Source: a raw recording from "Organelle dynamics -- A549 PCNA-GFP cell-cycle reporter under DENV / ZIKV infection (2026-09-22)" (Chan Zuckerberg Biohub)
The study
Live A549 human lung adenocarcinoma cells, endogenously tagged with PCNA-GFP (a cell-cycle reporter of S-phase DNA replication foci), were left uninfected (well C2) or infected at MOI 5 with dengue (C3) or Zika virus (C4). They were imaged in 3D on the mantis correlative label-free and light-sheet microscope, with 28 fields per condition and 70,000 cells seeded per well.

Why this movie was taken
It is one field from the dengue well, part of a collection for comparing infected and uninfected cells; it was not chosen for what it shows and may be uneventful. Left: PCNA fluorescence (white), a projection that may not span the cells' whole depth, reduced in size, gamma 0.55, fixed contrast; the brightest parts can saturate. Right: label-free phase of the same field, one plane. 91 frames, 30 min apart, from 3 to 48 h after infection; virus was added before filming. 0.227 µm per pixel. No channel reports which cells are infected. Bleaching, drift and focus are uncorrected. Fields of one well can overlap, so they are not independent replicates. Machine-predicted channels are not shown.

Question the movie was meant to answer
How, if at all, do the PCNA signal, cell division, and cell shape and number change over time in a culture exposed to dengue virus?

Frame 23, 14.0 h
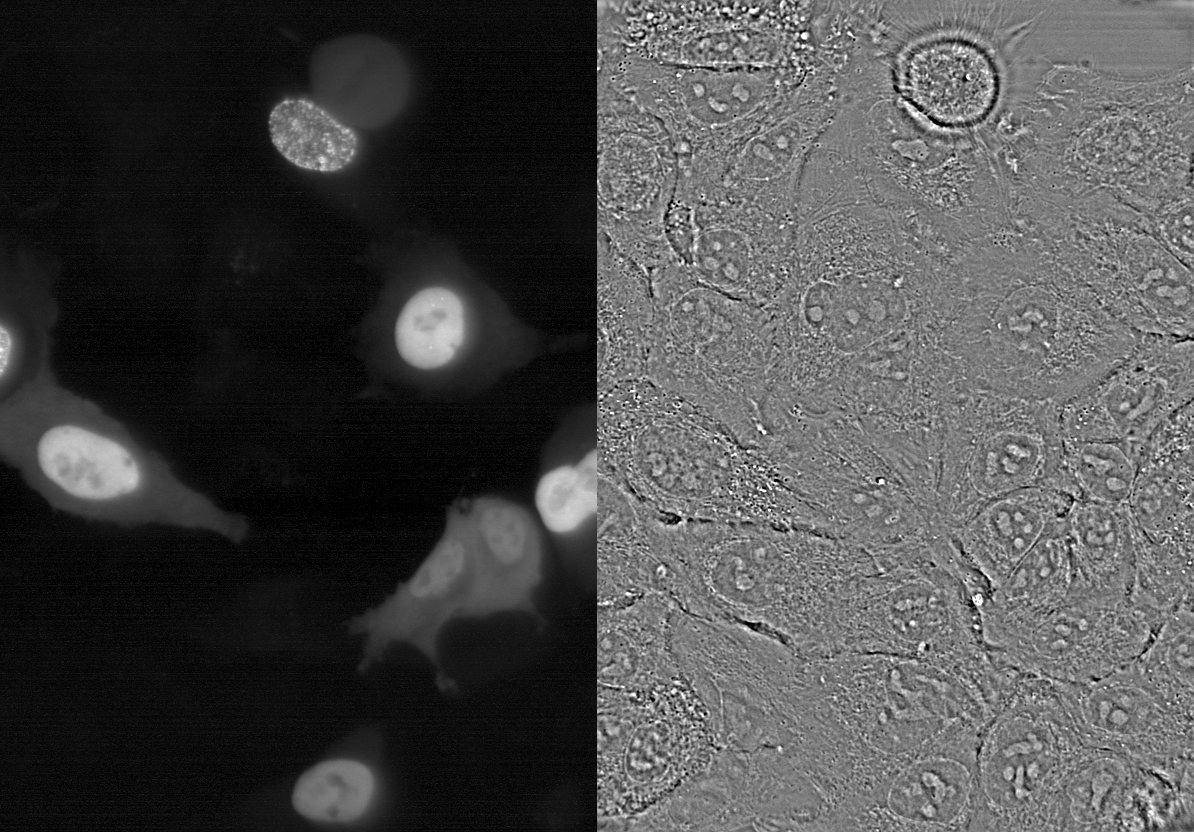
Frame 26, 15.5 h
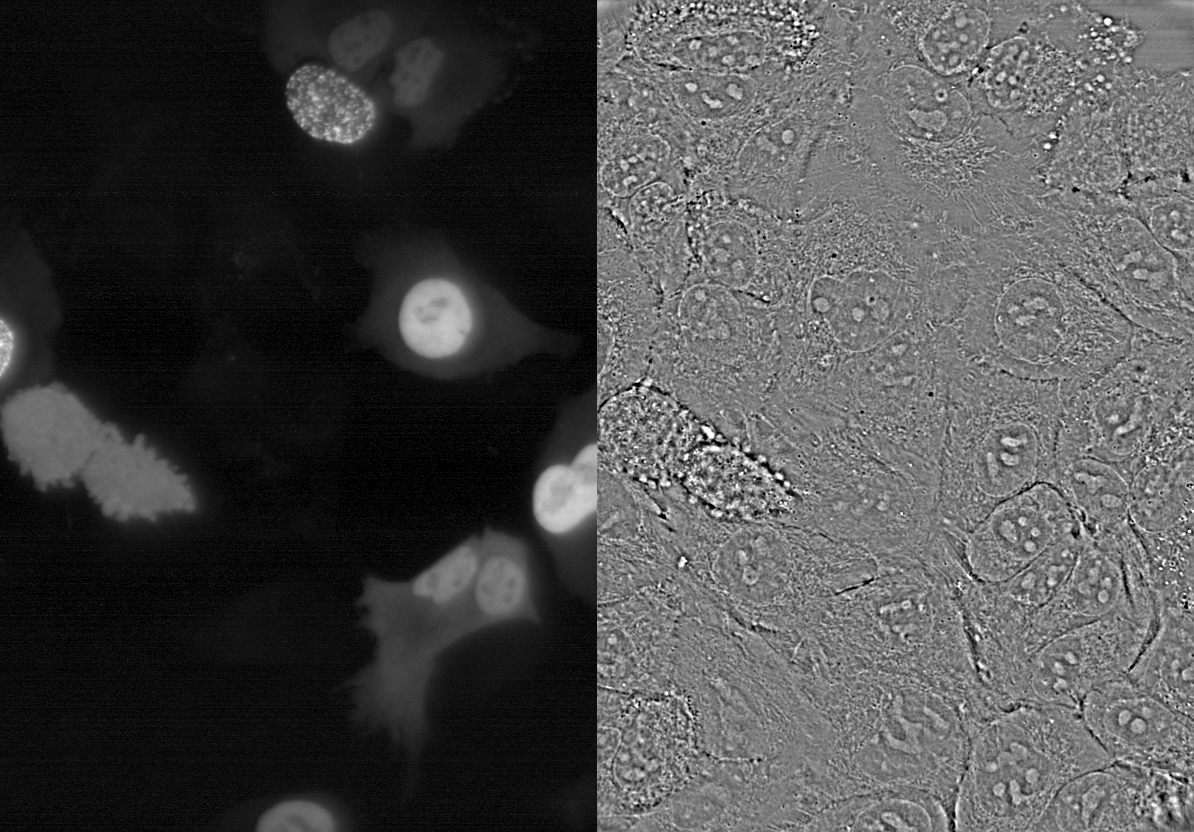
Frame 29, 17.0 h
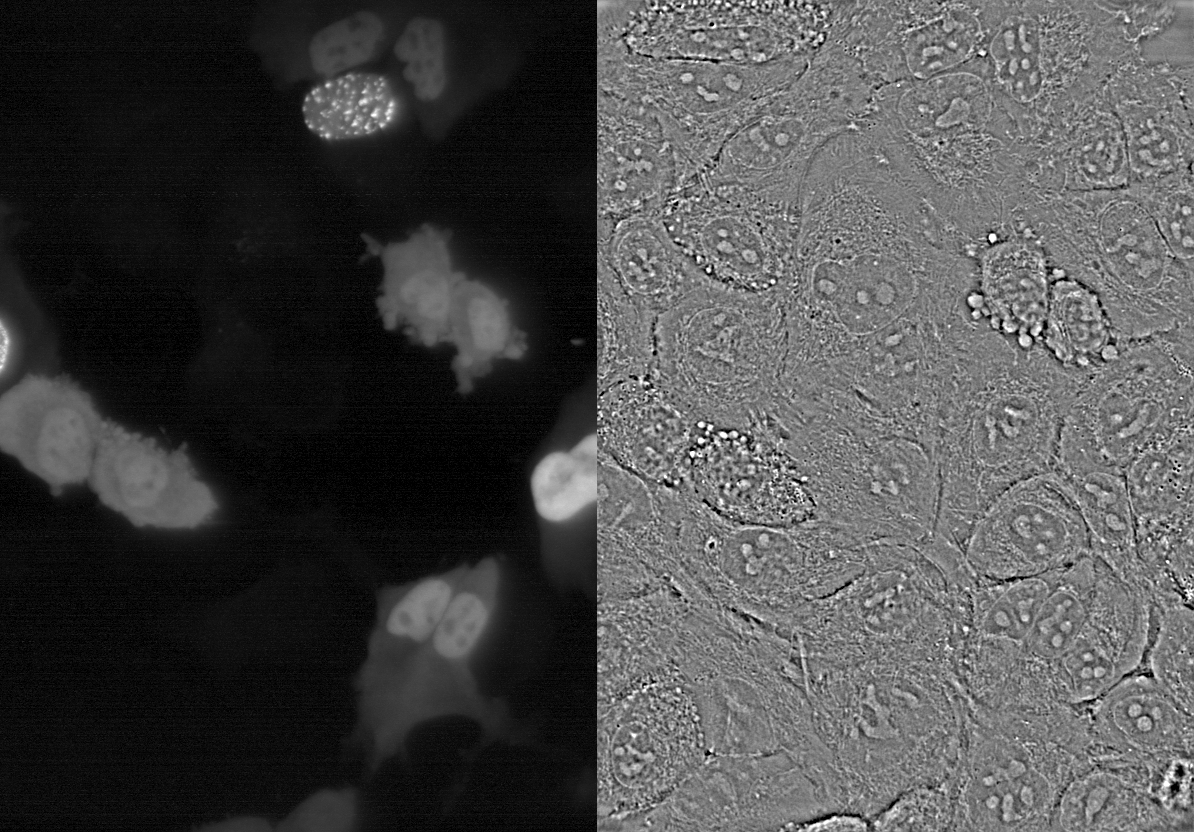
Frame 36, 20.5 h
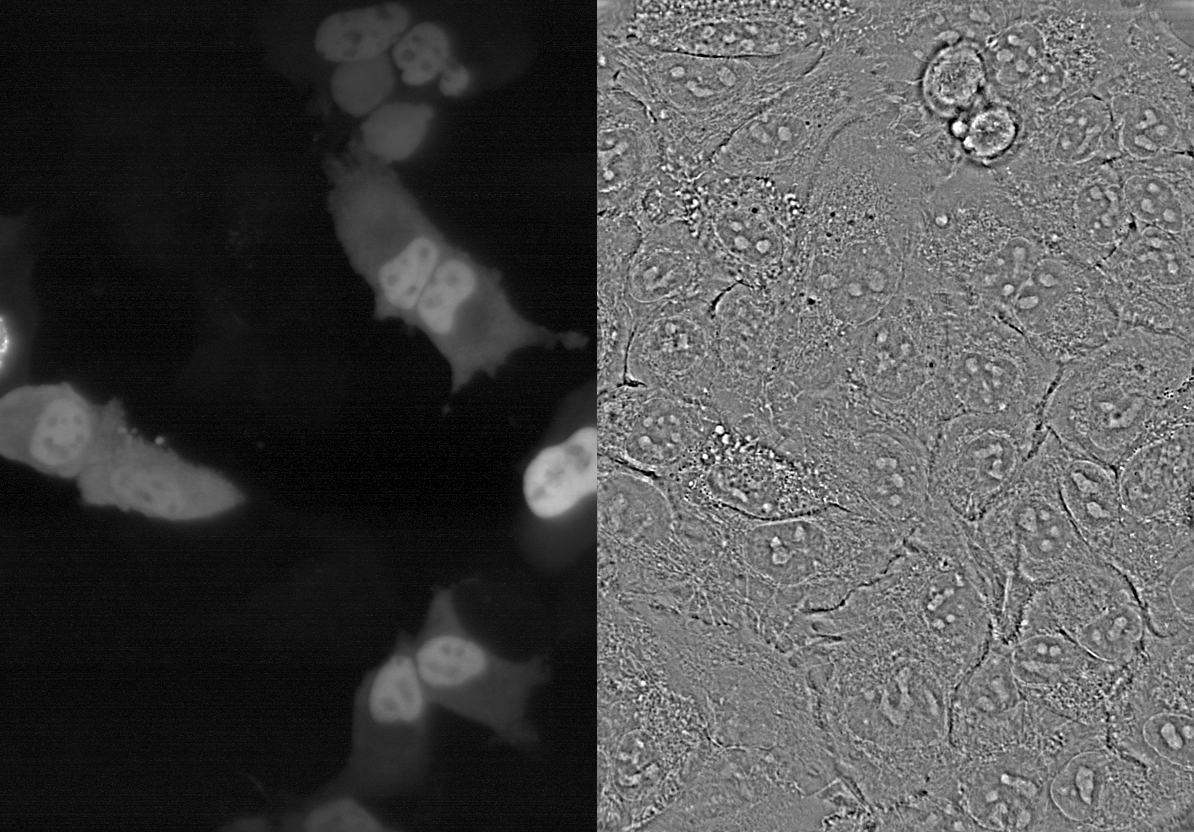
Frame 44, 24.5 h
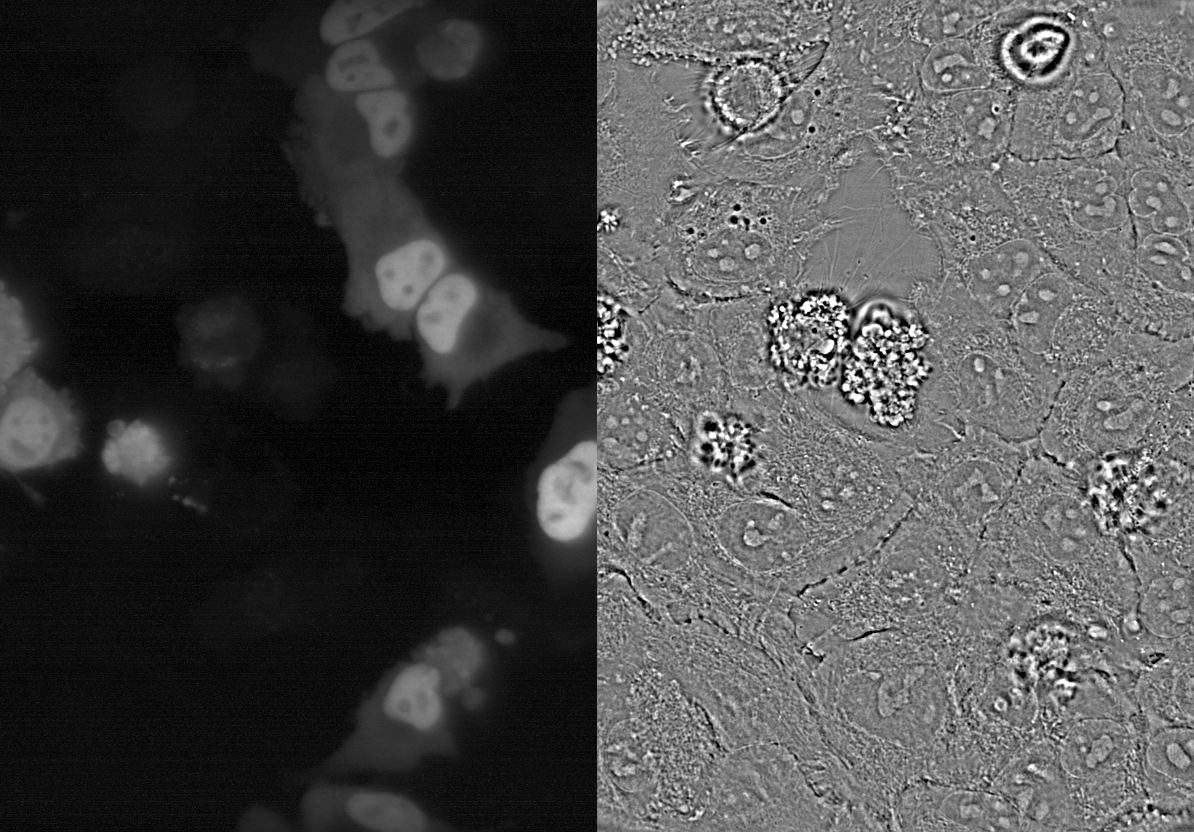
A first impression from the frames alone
Nearly all tagged daughters fail to re-enter S phase: only one of about twelve is seen doing so. Frames: six tagged mothers divide between about 12.5 and 20.5 h, but only one central daughter forms PCNA foci (27.5 h, about 11 h after birth). Others stay smooth much longer: its sister about 28 h, the newest upper pair about 27 h, the left sister about 21 h and the lower sister about 19 h, until collapse. Some daughters die too early to count. The notes treat this cell by cell and not as a group pattern. Established knowledge: A549 cells have functional p53, so p21-dependent G1 arrest is possible. Inference: mitosis runs normally but most daughters arrest or are delayed in G1, and death follows from that state. Infection, mother-cell replication stress, crowding or light dose could all cause it.

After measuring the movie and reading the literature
Few dengue-exposed daughter cells restart DNA copying
In this dengue-exposed field only 1 of 11 trackable newborn cells began copying its DNA again, fewer than uninfected cells born over the same hours, but five of the eleven were lost by about 11 hours, late-born uninfected cells were just as slow, and the cause is untested.

What could not be tested comes first: nothing shows which cells are infected, there is one well per condition, and p21, DNA synthesis, translation and density were not measured. Three comparisons also went against a dengue effect: all births together (p=0.118), all dengue fields together (p=0.29), and main daughters against late-born uninfected ones (no difference, p=0.93).

The count itself is right. Six tagged mothers divide between about 12.5 and 20.5 h, and 1 of 11 scorable daughters enters S phase, at 27.5 h, 11 h after birth. Five others stay smooth for 19.5-28.5 h; the remaining five are lost by 8-11 h. The foci index separates the entrant (maximum 17.5) from tracked smooth daughters (at most 8.0), apart from readings of 8-10 in the merged, edge-touching upper pair, which looks smooth by eye. The entrant touches its smooth sister, so focus or projection cannot explain that pair.

Against three uninfected fields, daughters born in the same window entered S in 7 of 9 cases within 10 h, against 0 of 11 here, eight of them still watched at 10 h (permutation by mother, p=0.020). I chose that window after seeing the data, and its control rests on five mothers, mostly one field. Two of five daughters in other dengue fields entered. A lower entry rate in this field is seen; infection as its cause is likely only at about 0.45.

The reader's chain from G1 arrest to death is not supported: cells also die after S phase. Inherited p21 quiescence, known in A549 with tagged PCNA (PMC11876327), remains possible. A stress response with translation arrest, reported in DENV4-infected A549 (PMC10653888), is another possibility and equally untested.

A side finding deserves follow-up. The entrant's foci dissolve after 7.5 h without the late-S peak. Across three dengue fields 5 of 7 S phases with a visible start lasted 3-10 h, against 0 of 17 scored control S phases. Two early entrants were normal, and including an edge-cut nucleus gives 5 of 8 and p about 0.10, so this is a lead.

The record has no paper and reports no such result. What is left as new is the birth-to-S timing and the shortened S phases in a dengue-exposed culture. The archived lineages from all 28 fields per well, with endpoint antigen, p21 and EdU, would decide it.

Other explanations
1. Crowding, medium depletion or light dose: about 0.25. For: late-born controls enter in 1 of 26, fewer than early-born controls (p=0.009), though follow-up is short. Against: birth-matched controls entered. Density not measured.
2. Chance, field choice or censoring: about 0.15. Six mothers here, five in the matched control, mostly one field, windows chosen afterwards, siblings correlated, about six informative daughters.
3. p53/p21 quiescence inherited from stressed mothers (the reader's view): about 0.12. For: known in A549 (PMC11876327); long smooth daughters also occur uninfected. Against: the mother S phase with visible onset was of normal length, one sister pair splits. p21 not measured. Could overlap with the lead explanation.
4. Focus, projection or display artefact: under 0.03. Foci resolve beside a smooth sister in the same frames; weakest for the dim, edge-touching upper pair.
5. Abnormal mitotic exit in some daughters: possible for the D pair, whose right member stays blebby with weak nuclear PCNA until death at f42; cannot explain the central sister.

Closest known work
Nearest opened: PMC11876327, A549 and other lung cancer lines with endogenously tagged PCNA; p21-dependent quiescence downstream of replication stress and prolonged G0/G1-like daughters. Same: cell line, reporter type, long smooth state. Differs: no virus.
PMC10653888 (opened): DENV4 and Zika in A549; eIF2alpha phosphorylation peaks at 24 h, translation arrest in DENV4 only. Differs: no cell-cycle readout in the passages read.
Abstracts only: PMC5364389, mother S-phase damage sets daughter p21; PMC10359942, stressed mothers pre-set daughter quiescence; PMC11765805, PCNA leaves forks quickly under hydroxyurea; PMC5593535, classical swine fever virus and p53 arrest in macrophages; PMC3360651, RSV matrix protein and p53-dependent G1 arrest in A549.
Left as new: only the birth-to-S-entry timing of dengue-exposed daughters, and the shortened S phases; neither was found in checks, which is a limited search.

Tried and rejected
Focus loss hiding foci: rejected for the central pair. Saturation: rejected for scored main tracks. First segmentation run gave no output, replaced; automatic identities swap at touching nuclei, so lineages were joined by eye. Death specific to G1: not supported. Prolonged post-S without mitosis as a dengue mark: rejected, a control nucleus did the same for over 10 h (track 40).
Correction to my first report: its 5 of 6 shortened S phases (Mann-Whitney p=0.018) left out main-movie track 1/16, which was normal. Adding it gives 5 of 7, p about 0.02; adding the left-edge nucleus gives 5 of 8, p about 0.10 (both by hand from a check durations, normal approximation, nuclei treated as independent).
Projection, reduction and excerpting: a partial-depth projection or 8-bit display could hide faint foci in the dim upper pair (mean about 0.10), not in the bright central sister. Field edges truncate follow-up. Six of 84 fields were used, so sampling could have produced the contrast. Dimming was not corrected; the index is normalised to nuclear mean.

